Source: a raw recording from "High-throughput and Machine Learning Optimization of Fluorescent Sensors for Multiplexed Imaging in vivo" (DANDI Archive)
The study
The project optimizes genetically encoded fluorescent sensors and asks how well they report neuronal activity in living mice. Neurons in primary visual cortex express one green or red calcium indicator; several fields and depths per mouse are filmed by two-photon microscopy.

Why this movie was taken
It is one of many recordings in the collection, not chosen for what it shows, and may be uneventful. Mouse C01 (file label "jRGECO1a Control", age P90), imaging site 2, field 3, 170 um deep, excitation 1100 nm. Neurons express jRGECO1a, a red indicator that brightens as calcium rises with firing. Drifting gratings were shown, but their times and directions are not in the file. Left: fluorescence in gray. Right: dF/F of the same field, against each pixel's 25th percentile in this clip, from -9.9% (black) to +89.9% (white), slightly smoothed; its fine flickering grain is noise. The clip is an excerpt (raw frames 5154-6953 of 9640, 30 Hz), 12 raw frames averaged per frame, so 0.4 s per frame and 0-59.6 s of clip time; faster events are blurred. No motion or bleaching correction; orientation may be rotated or mirrored; scale not recorded.

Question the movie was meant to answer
Does jRGECO1a fluorescence change in this field during the visual stimulation period, and if so where, when and by how much?

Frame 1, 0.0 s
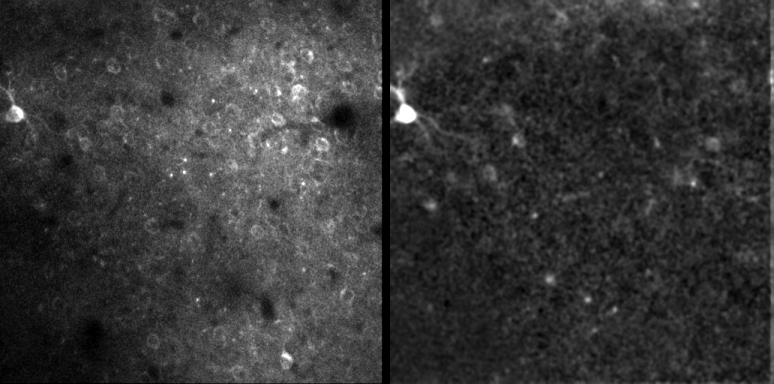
This is layer 2/3 of a living mouse's visual cortex, judging by the 170 µm depth. Its neurons receive thalamic and local cortical input, and many, in other work, fire preferentially to particular grating orientations. Spikes open voltage-gated calcium channels in the soma and, by back-propagating, in the dendrites. Calcium-loaded calmodulin in jRGECO1a then binds its partner peptide and brightens the attached red fluorophore. Pumps and buffers clear the calcium afterwards, so each burst leaves a signal lasting far longer than the spikes. The recording asks which cells produce such signals during gratings.

Most somata appear as faint rings because the indicator is largely kept out of the nucleus; the dark round gaps are probably blood vessels. Small, compact bright spots may be indicator accumulated in lysosomes, a known habit of this sensor, or processes cut in cross-section.

One neuron at the field's edge is already strongly calcium-loaded: its soma saturates the dF/F scale, at least 90% above its baseline, and the rise extends into its thick process and thin dendrites, as expected from recent burst firing. A few other somata and small spots are modestly raised, while most of the population is near baseline. The bright soma near the opposite border shows little dF/F, so its brightness reflects high resting fluorescence, not a transient. Whether a grating is on is unknown.

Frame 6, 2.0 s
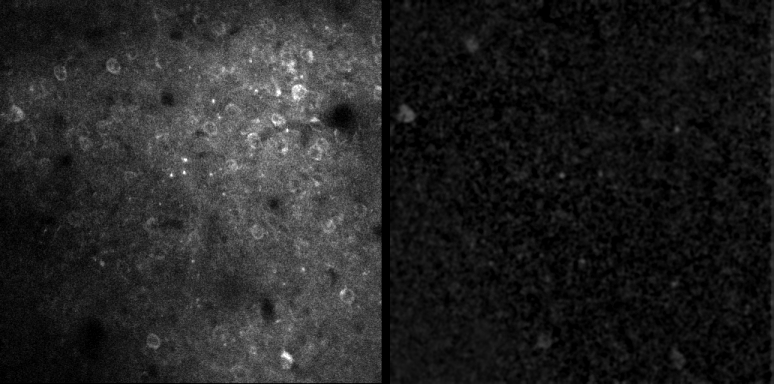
The strongly loaded neuron at the field's edge has stopped firing or nearly so, and is clearing its calcium. Its fluorescence stays about 165 to 175% above baseline through 0.8 s, is still above the display ceiling at 1.2 s, then falls to a weak residual of about 27% by 2.0 s. Its thin dendrites lose signal faster: at 1.2 s they keep roughly two fifths of their peak while the soma keeps about 70%, as expected where a large membrane area per volume lets pumps act sooner. The fall, roughly halving every 0.4 s, matches the 0.39 s half-decay reported for this sensor in mouse visual cortex (PMC4846379), so it reflects calcium extrusion and the sensor's own release of calcium together.

Other somata join briefly and at different times: one near the bursting cell at 0.8 s, then others at 1.2 s, including one in mid-field and one far from it. All have faded or nearly so by 2.0 s, so these cells did not fire as one synchronous group. Diffuse neuropil signal also drops, suggesting less shared axonal and dendritic activity. A stimulus ending would fit, but so would spontaneous activity subsiding.

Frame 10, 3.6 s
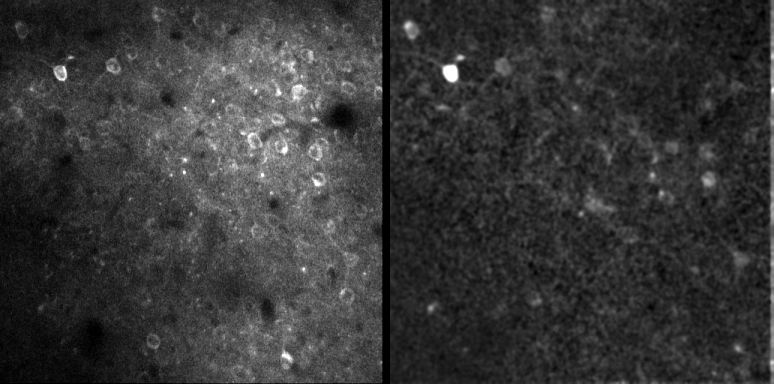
A second neuron has begun firing strongly, while the first has finished clearing its calcium and sits near baseline. The new cell, a short distance along the same side of the field, is only faintly raised at 2.4 to 2.8 s, clearly brighter at 3.2 s and saturated by 3.6 s, when a neighbouring process and thin dendrite-like branches also light up. A climb over successive 0.4 s bins suggests continued or accelerating spiking, with each calcium increment adding to the last before extrusion can catch up.

At 3.6 s a soma near the adjacent corner, another beside the bursting cell and several in the densely labelled region are moderately raised. Diffuse neuropil and a branching mid-field patch brighten too, so local axons and dendrites are probably sharing the input. A grating onset would fit, as would spontaneous network activity. The compact spots at 2.4 s mostly vanish by 2.8 s; they may be brief activity in processes or tissue movement, which the brightened field margin also suggests and which could contribute to the weaker changes.

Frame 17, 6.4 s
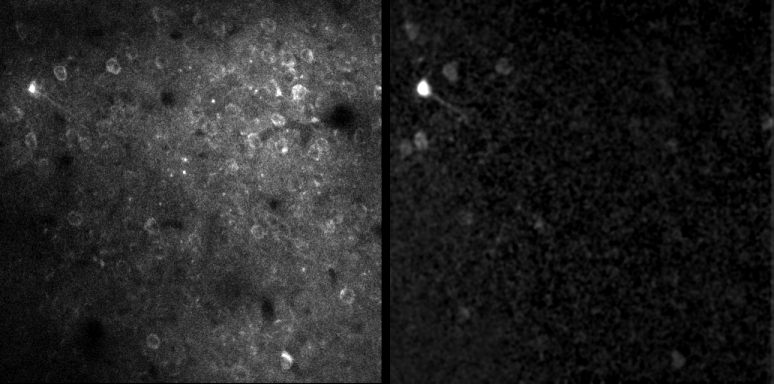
The second neuron is firing in separate bouts rather than continuously, and activity then passes to a neuron right beside it. The second soma falls from saturation to moderate by 4.0 s, holds there at 4.4 s, saturates again at 4.8 s and is weak by 5.6 s, so fresh spikes probably reloaded it before extrusion finished. After a small rise at 6.0 s it fades.

The adjacent neuron, near baseline until 5.6 s, brightens at 6.0 s and saturates by 6.4 s while its dendrite stays lit, as expected from a burst with calcium entering soma and dendrite together. A third local cell peaks at 6.0 s with faint processes, then drops. In the densely labelled region, one soma is raised at 4.0 s and another from 4.4 s.

Neuropil brightens at 4.8 and 6.0 s and is dark by 6.4 s, so shared input is probably intermittent. Different faint rings come into view as activity moves between cells; because a resting cell's ring is dim and brightens with calcium, this need not mean that the tissue moved. Grating responses cannot be separated from spontaneous firing.

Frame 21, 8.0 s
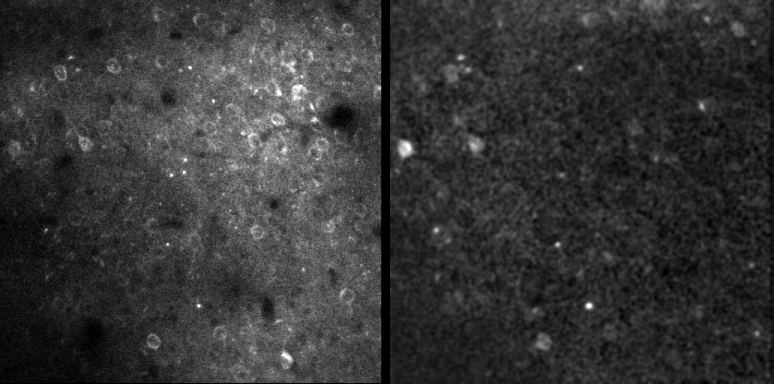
The neuron that was bursting at 6.4 s has probably fallen silent and is clearing its calcium, while a soma at the nearby field edge becomes active. The bursting cell drops from saturation to moderate by 6.8 s, when its dendrite has vanished, and is near baseline by 7.6 s. The edge soma is raised from 7.2 s, holds at 7.6 s and is strongest at 8.0 s, consistent with repeated spiking outpacing extrusion. A soma close to it joins only at 8.0 s.

Elsewhere, a soma near the opposite border peaks at 6.8 s, weakens, then brightens again at 8.0 s, suggesting a second bout. Diffuse neuropil signal also rises at 7.2 s, dips and returns at 8.0 s.

Different cell rings and compact spots come into view from 7.2 s, including a raised corner soma. The fine structure of silent cells barely changes at the same time, so activity explains these appearances better than tissue moving through focus, though a brief small shift cannot be excluded. No synchronous, field-wide somatic response marks a grating onset.

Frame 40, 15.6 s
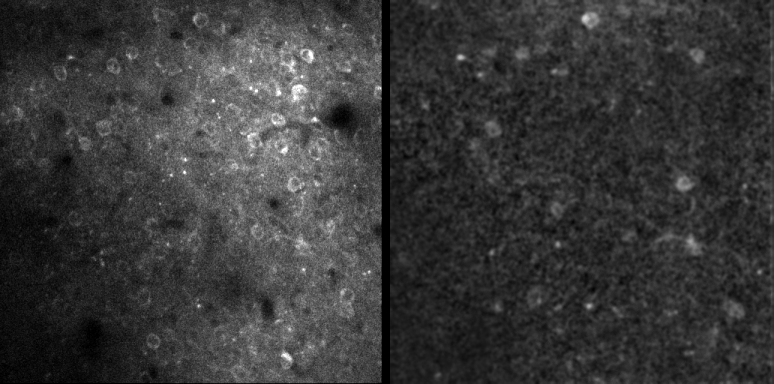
The local network goes through a quiet spell lasting several seconds, broken at 14.8 s by an abrupt, brief, widespread activation. First, the edge soma peaks at 8.0 to 8.4 s, when neuropil and a soma near the opposite border also brighten, and then clears most of its calcium by 9.2 s. By 10.4 s most cells and the neuropil are near baseline. The edge cell's neighbour is the exception: it dims at 10.4 s, is clearer at 12.0 and 13.2 s and is gone by 14.4 s, so it probably fired again at a low rate.

Between 14.4 and 14.8 s, neuropil rises by about 8% across the field, a neuron on the densely labelled side lights its soma and branching dendrites, and several separated somata rise moderately. By 15.2 s neuropil is back near baseline. At 15.6 s a second wave follows: at least half a dozen somata are raised but unsaturated, and the same neuron rises again beside a curved, lit dendrite.

Such a rapid rise in somata, dendrites and neuropil together suggests shared synaptic input, from a grating or a spontaneous shift in network state. Newly visible rings are expected when dim resting cells load with calcium, so they do not by themselves show tissue moving through focus.

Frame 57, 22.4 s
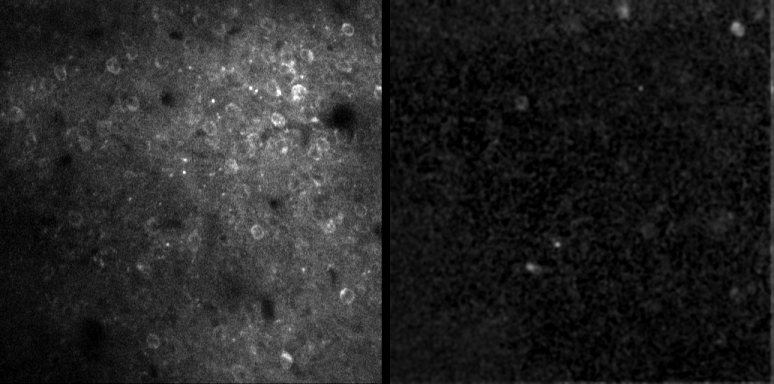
A mid-field neuron fires a strong burst that fills its dendritic tree with calcium, and two neurons near the field border burst together just before the interval ends. The scattered activity first peaks again at 16.0 s, with neuropil about 10% up, and has mostly cleared by 16.8 s. The mid-field soma begins rising at 17.2 s and is near saturation by 18.0 s with its branching dendrites lit, as back-propagating spikes would produce. By 18.8 s the dendrites keep about 30% of their signal and the soma about 43%, a modest dendrite-first decline; little remains by 20.0 s.

A compact cell body or thick process nearby is raised at 18.0 s, drops by 18.8 s, is high again from 19.2 to 20.4 s and peaks at 22.0 s. It therefore fires in repeated bouts rather than continuously. A soma toward the corner saturates at 18.0 and 18.4 s, and a different set, including an adjacent pair, is raised at 21.2 s.

At 22.0 s a corner soma and a margin neuron with lit dendrites saturate together. Both have lost more than half their signal by 22.4 s, when neuropil is dark, consistent with spiking that stopped abruptly. The staggered activity gives no clear grating onset.

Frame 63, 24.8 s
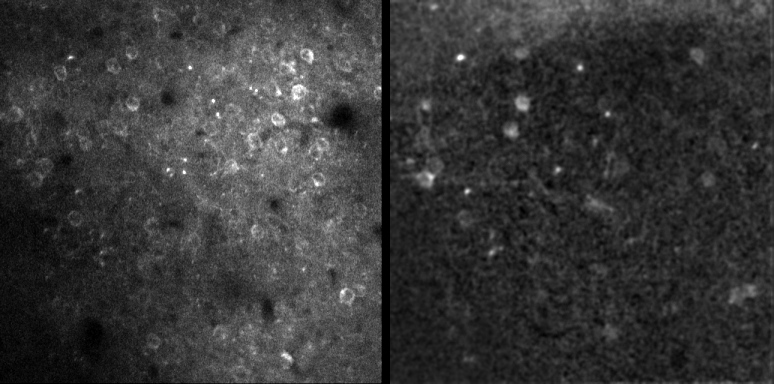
One neuron in the densely labelled region goes through a full calcium rise and fall, staying clearly visible throughout. Its soma brightens modestly at 22.8 s, dips, peaks at 23.6 s, then weakens through 24.4 s and is near baseline by 24.8 s, so renewed spiking followed by extrusion explains it well.

A distant neuron, the one that fired in bouts between 3 and 5 s, becomes strongly raised at 23.6 s with thin processes lit, as a burst would produce, and falls to less than half by 24.0 s and near baseline by 24.4 s. That pace is ordinary for this sensor, whose half-decay in mouse visual cortex was measured at about 0.4 s (PMC4846379), so clearance alone can account for it. The slower fall of the first cell probably reflects some continued spiking.

At 24.8 s an adjacent pair of somata and a cell near the field edge are raised, some beside lit processes, and neuropil is slightly up. A diffuse band also brightens along one margin from 23.6 s. Local neuropil activity, a change in the shadow of an overlying vessel or tissue movement could each produce the band, and a grating onset cannot be read from it.

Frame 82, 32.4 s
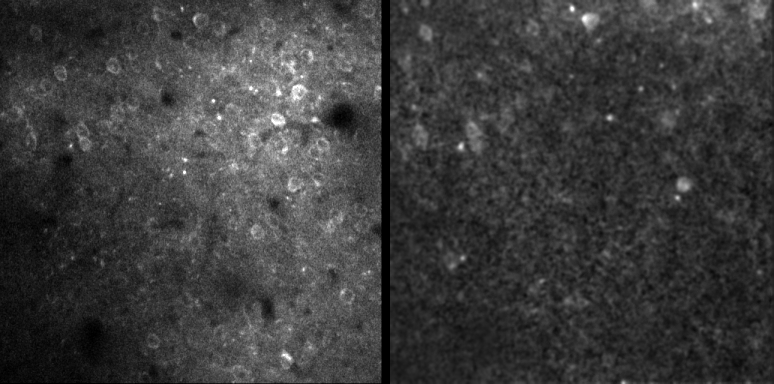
Neurons fire in two large, closely spaced waves after the network twice falls quiet. At 30.4 s a neuron near one side saturates with several radiating dendrites lit, while somata scattered over the field are strong with it; by 30.8 s its dendrites keep about a fifth of their signal and its soma 40%, a dendrite-first decline. A neuron at the field margin also rises at 30.4 s and then fires the strongest burst of the interval at 31.2 s, about 180% above baseline, with a tapering dendrite lit. By 32.4 s its soma and dendrite have both fallen to about 40%, so here the two clear in parallel. Two mid-field somata are also strongly raised at 31.2 s; one keeps a moderate signal at 32.4 s, while the other has faded.

Between the quiet moments at 26.0 and 30.0 s, different cells take turns. One soma builds up from 26.4 s, peaks at 27.2 s and drops; another is strong from 28.4 s, peaks at 29.2 s and reloads at 30.4 s. A spindle-shaped edge cell peaks at 28.8 s, declines smoothly to 30.0 s and rises again, as two bouts would produce.

Neuropil brightens at 27.2, 30.4 and 31.2 s, consistent with intermittent shared input, spontaneous or visual. Compact spots also flare in the quiet frames; brief calcium entry into small processes is the simpler reading where they are not fixed bright deposits.

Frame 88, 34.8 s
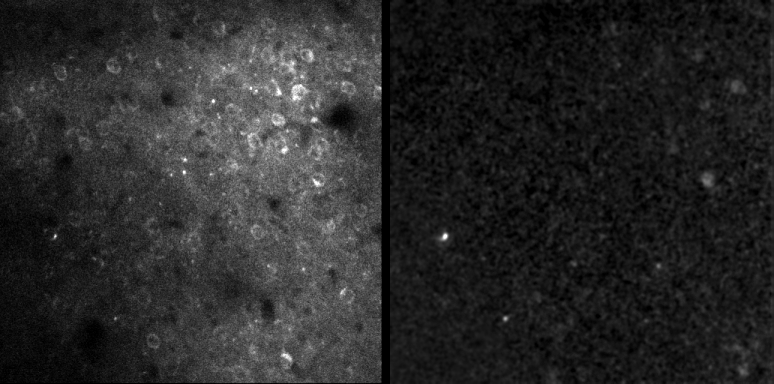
A tight group of neurons in the densely labelled region fires almost together, the clearest coordinated local response so far. Around half a dozen neighbouring somata are raised at 32.8 s, and most are strong by 33.2 s. A mid-field neuron with short lit dendrites joins them, then is faint by 33.6 s. Most of the group clears over the next second. One member stays strong until 34.0 s, suggesting longer spiking, while a cell beside the large vessel starts later, saturates by 33.6 s and is weak by 34.4 s.

The margin neuron's ring fades between 32.4 and 32.8 s, but its calcium had been falling steadily since 31.2 s, so this is the end of its own clearance. The fine structure of silent cells does not change as the group switches on, so the sudden onset is probably real firing.

Neuropil is about 10% up across the field at 32.8 s and dims with the group, leaving the network quiet by 34.8 s. Shared input fits, perhaps a grating to which these cells are similarly tuned, but spontaneous co-activation is equally possible.

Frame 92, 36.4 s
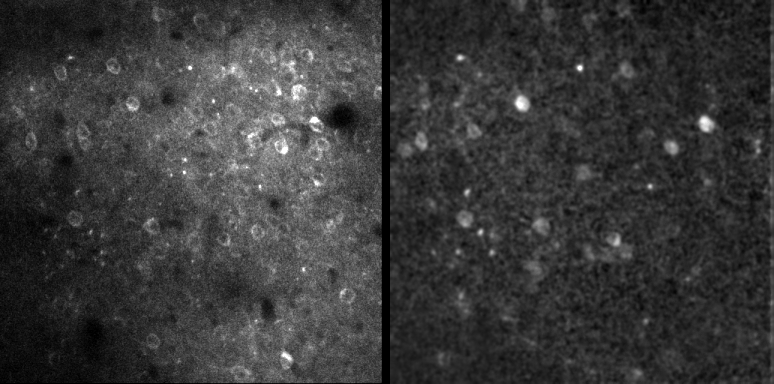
The network leaves its quiet spell with two quick, mostly different sets of active neurons. A spindle-shaped soma near the field edge is raised at 35.2 s and saturates at 35.6 s, just as a cell at another margin saturates with a thin dendrite lit, a burst-like pattern. Three mid-field somata are raised with them. By 36.0 s the margin soma has halved and its dendrite has fallen slightly further, and by 36.4 s the soma is faint. The spindle-shaped cell stays raised, as residual calcium would.

At 36.4 s a soma beside the large vessel becomes strong, with a neighbour; it is not the vessel-side cell that fired at 33.6 s, which has returned to baseline. Another soma, on the sparsely labelled side, also becomes strong from near baseline. Its resting ring is dim, so it becomes obvious only when calcium rises.

Neuropil and the mid-field somata dim at 36.0 s and partly recover by 36.4 s. A drop to half within 0.4 s is ordinary for this sensor (PMC4846379), and silent cells keep their fine structure through the swing, so brief, repeated shared input is a better reading than movement. Two waves less than a second apart do not identify a grating onset.

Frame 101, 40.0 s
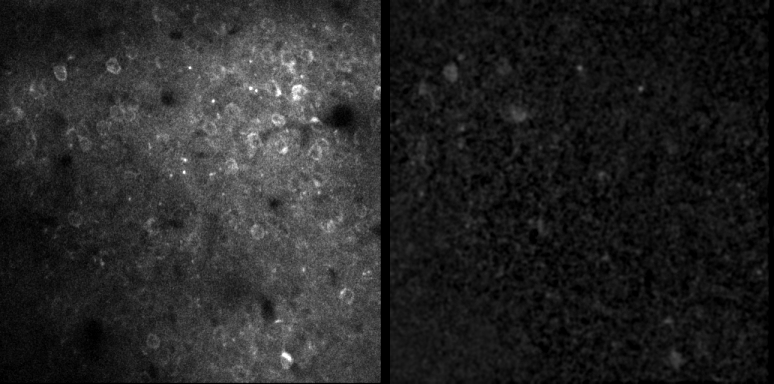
Two neurons fire strong bursts less than half a second apart, and the field then falls quiet. One, on the sparsely labelled side, dims after 36.4 s and then saturates at 37.2 s, about 140% above baseline, before roughly halving with each 0.4 s step. The other, near the densely labelled centre, is moderate at 36.4 s, faint at 36.8 s and strongest at 37.6 s, so fresh spikes probably reloaded both before extrusion finished. Neuropil is about 8 to 9% up in those two frames, so the bursts come during brief shared input. The second cell is nearly at baseline by 38.4 s with part of its ring still visible, consistent with extrusion. The vessel-side soma declines from 36.4 s, as after a finished bout.

One mid-field soma stays moderate to 38.4 s as others fade. At 38.8 to 39.2 s a cell just beside the first burster rises while the burster itself stays low, so activity passes to a neighbour. At 39.2 s a spindle-shaped edge soma, a cell with short processes and curved, dendrite-like branches are raised with the neuropil.

By 40.0 s nearly all are quiet, and the spindle cell's dim resting ring is hard to see again once its calcium has cleared. No grating response is identifiable.

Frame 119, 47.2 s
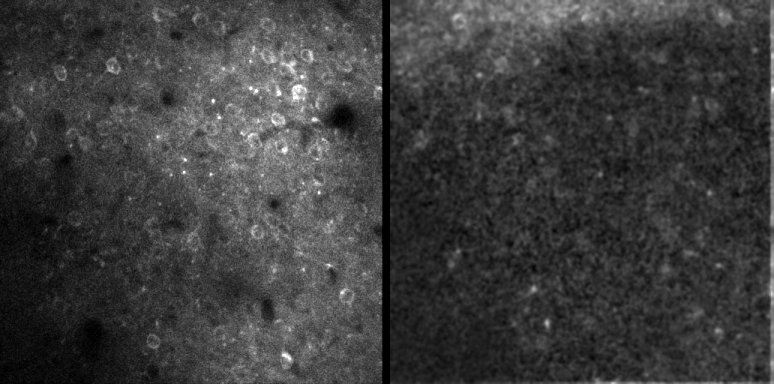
A neuron near the field edge fires two separate bursts, and the cell beside it is most active in between. The edge neuron is strongly loaded at 41.2 s, almost at baseline at 42.4 s, then saturated from 43.6 to 44.0 s with a thin dendrite lit, as a stronger second burst would produce. By 44.8 s dendrite and soma are both low, and by 46.0 s the cell is clear; the thin process is too weak to say which cleared first. Its neighbour is faint at 41.2 s, moderately raised from 42.4 s and strongest at 42.8 s, then declines; its ring stays in view, so this is probably real spiking and extrusion. The two neighbours therefore do not simply share one drive.

Other cells take brief turns. A mid-field soma raised at 44.8 s is back near baseline at 46.0 s with its ring intact, favouring calcium clearance.

A diffuse band brightens along one margin at 41.2 s and again, more strongly, from 46.0 to 47.2 s. Narrow field borders show that the tissue also slides slightly sideways during the second rise but not clearly during the first. Local neuropil activity, a changing shadow from an overlying vessel and movement all remain possible, and the band alone neither shows nor excludes a grating response.

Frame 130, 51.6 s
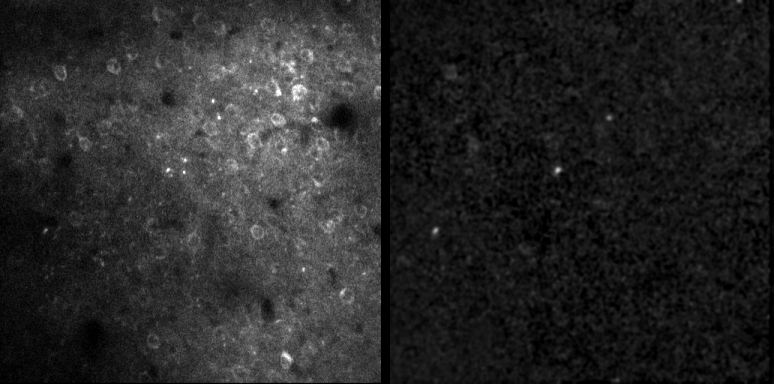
A wide but brief recruitment at 48.4 s gives way to short bursts in single neurons. At 48.4 s neuropil is about 12% up, an edge neuron saturates with a thin dendrite lit, a corner soma saturates and several other somata rise; most have dropped by 48.8 s. Two close neighbours in mid-field then overlap in sequence: the first is strong at 48.0 s, peaks at 48.4 s and is near baseline by 49.2 s, and the second is moderately raised at 48.8 s and low by 49.6 s with its ring still in view. A soma beside the large vessel is also raised from 48.8 to 49.6 s. A neuron at the field margin then bursts, saturating at 49.6 s with its branches lit; by 50.0 s the branches keep under 30% of their signal and the soma 45%, again dendrite first.

An edge soma active at 49.2 s saturates again at 50.0 s with a thin process and is faint by 50.8 s, roughly halving with each 0.4 s step as ordinary clearance would. Another soma is raised at 49.6 s, low at 50.0 s and stronger at 50.8 s, fitting two small bouts.

By 51.6 s neurons and neuropil are quiet, yet two compact spots remain lit; they may be indicator deposits or small processes still carrying calcium. The 48.4 s recruitment could follow a grating or a spontaneous shift in network state.

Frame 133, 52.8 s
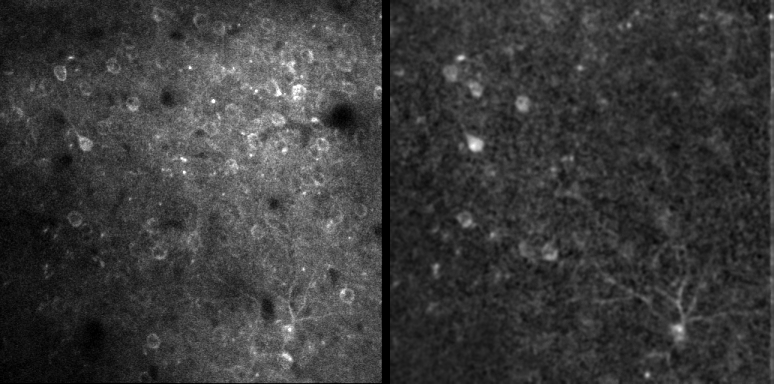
The network leaves one of its quietest spells with the most abrupt widespread activation so far. Somata and neuropil are near baseline through 52.4 s. Within the next 0.4 s bin, a neuron beside the high-resting-fluorescence soma lights up with a long, branching dendritic tree, as back-propagating spikes from a burst would produce. A distant neuron becomes strongly raised along with the base of its process, and at least half a dozen other somata rise moderately, mostly in the sparsely labelled part of the field.

Neuropil brightens by about 11% almost everywhere at the same time, so shared synaptic input probably recruits these cells. A grating onset fits well, but so does a spontaneous shift in network state.

Some rings were already visible while dark, including those of the strongly raised neuron and one moderate cell, which favours real calcium entry there. A brightened field border shows that the tissue also slid slightly sideways, as it may when an animal moves, but lit dendrites and ordinary somatic rises cannot be explained by a sideways shift, and silent cells keep most of their fine structure. The compact spots had already faded by 52.0 to 52.4 s, while the somata were quiet.

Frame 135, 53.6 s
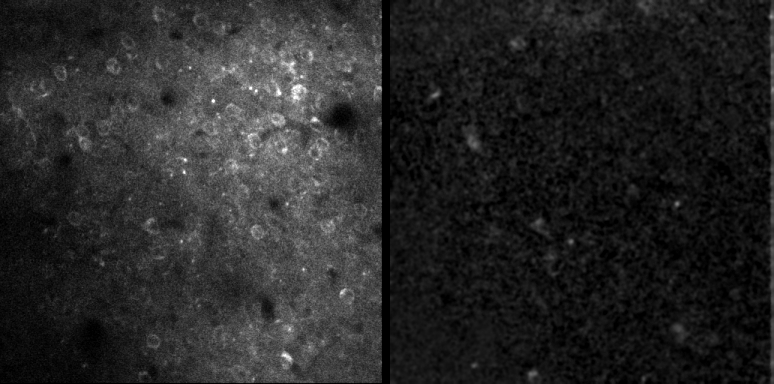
The widespread activation ends within about a second, and the network falls quiet again. In the branching neuron, most of the dendritic tree is dark by 53.2 s, leaving one thick proximal dendrite and a moderate soma; the dendrites keep about 40% of their signal against 70% in the soma, and by 53.6 s only a weak somatic residual is obvious. This again fits faster calcium clearance in thin dendrites. The distant, strongly raised neuron stays loaded through 53.2 s and is weak by 53.6 s, as its spiking probably stops.

The active set also changes at 53.2 s: a mid-field soma and several cells near one margin rise as others dim, but nearly all are low by 53.6 s. One moderately raised soma vanishes in a single bin as its ring fades, which clearance of a modest signal could produce without movement.

Neuropil dims slightly, then drops sharply almost everywhere, suggesting that shared input was brief. Several clear rings show little dF/F at 53.6 s, so the quiet is not simply lost focus. A transient onset response or a short spontaneous event fits better than sustained grating drive.

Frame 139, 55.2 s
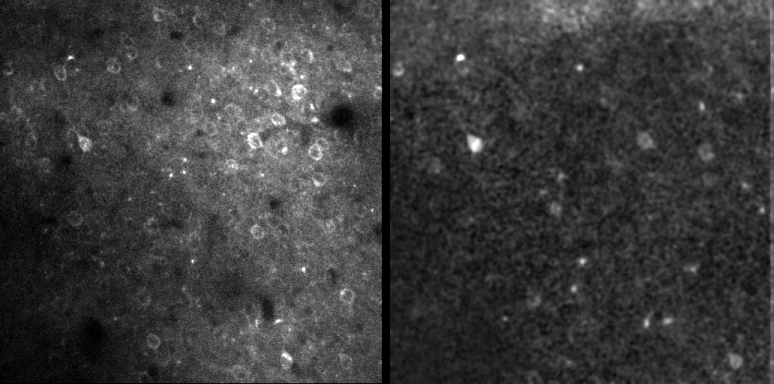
A pear-shaped neuron on the sparsely labelled side fires strongly as the network leaves another quiet moment. Its soma is weak at 53.6 s, moderate at 54.0 s with its tapering process lit, then low at 54.4 s, when neuropil is also at its darkest. It rises again at 54.8 s and saturates by 55.2 s.

The first swing could be a small bout: soma and dendrite rise together and lose more than half their signal in one 0.4 s step, an ordinary pace for this sensor (PMC4846379), while silent cells keep their fine structure. A compact spot nearby brightens in step, perhaps a small process sharing the activity, so a very local shift cannot be wholly excluded. The final rise is the stronger evidence of spiking, because the soma brightens sharply from 54.8 to 55.2 s with its position unchanged.

Two somata in the densely labelled region brighten moderately at 55.2 s, with rings visible beforehand, so they probably fired too. Neuropil rises with them by about 12% over two bins, consistent with shared input, and a diffuse band brightens further along one margin. Local activity, a vessel's changing shadow or movement could cause that band, so a grating onset remains possible but unproven.

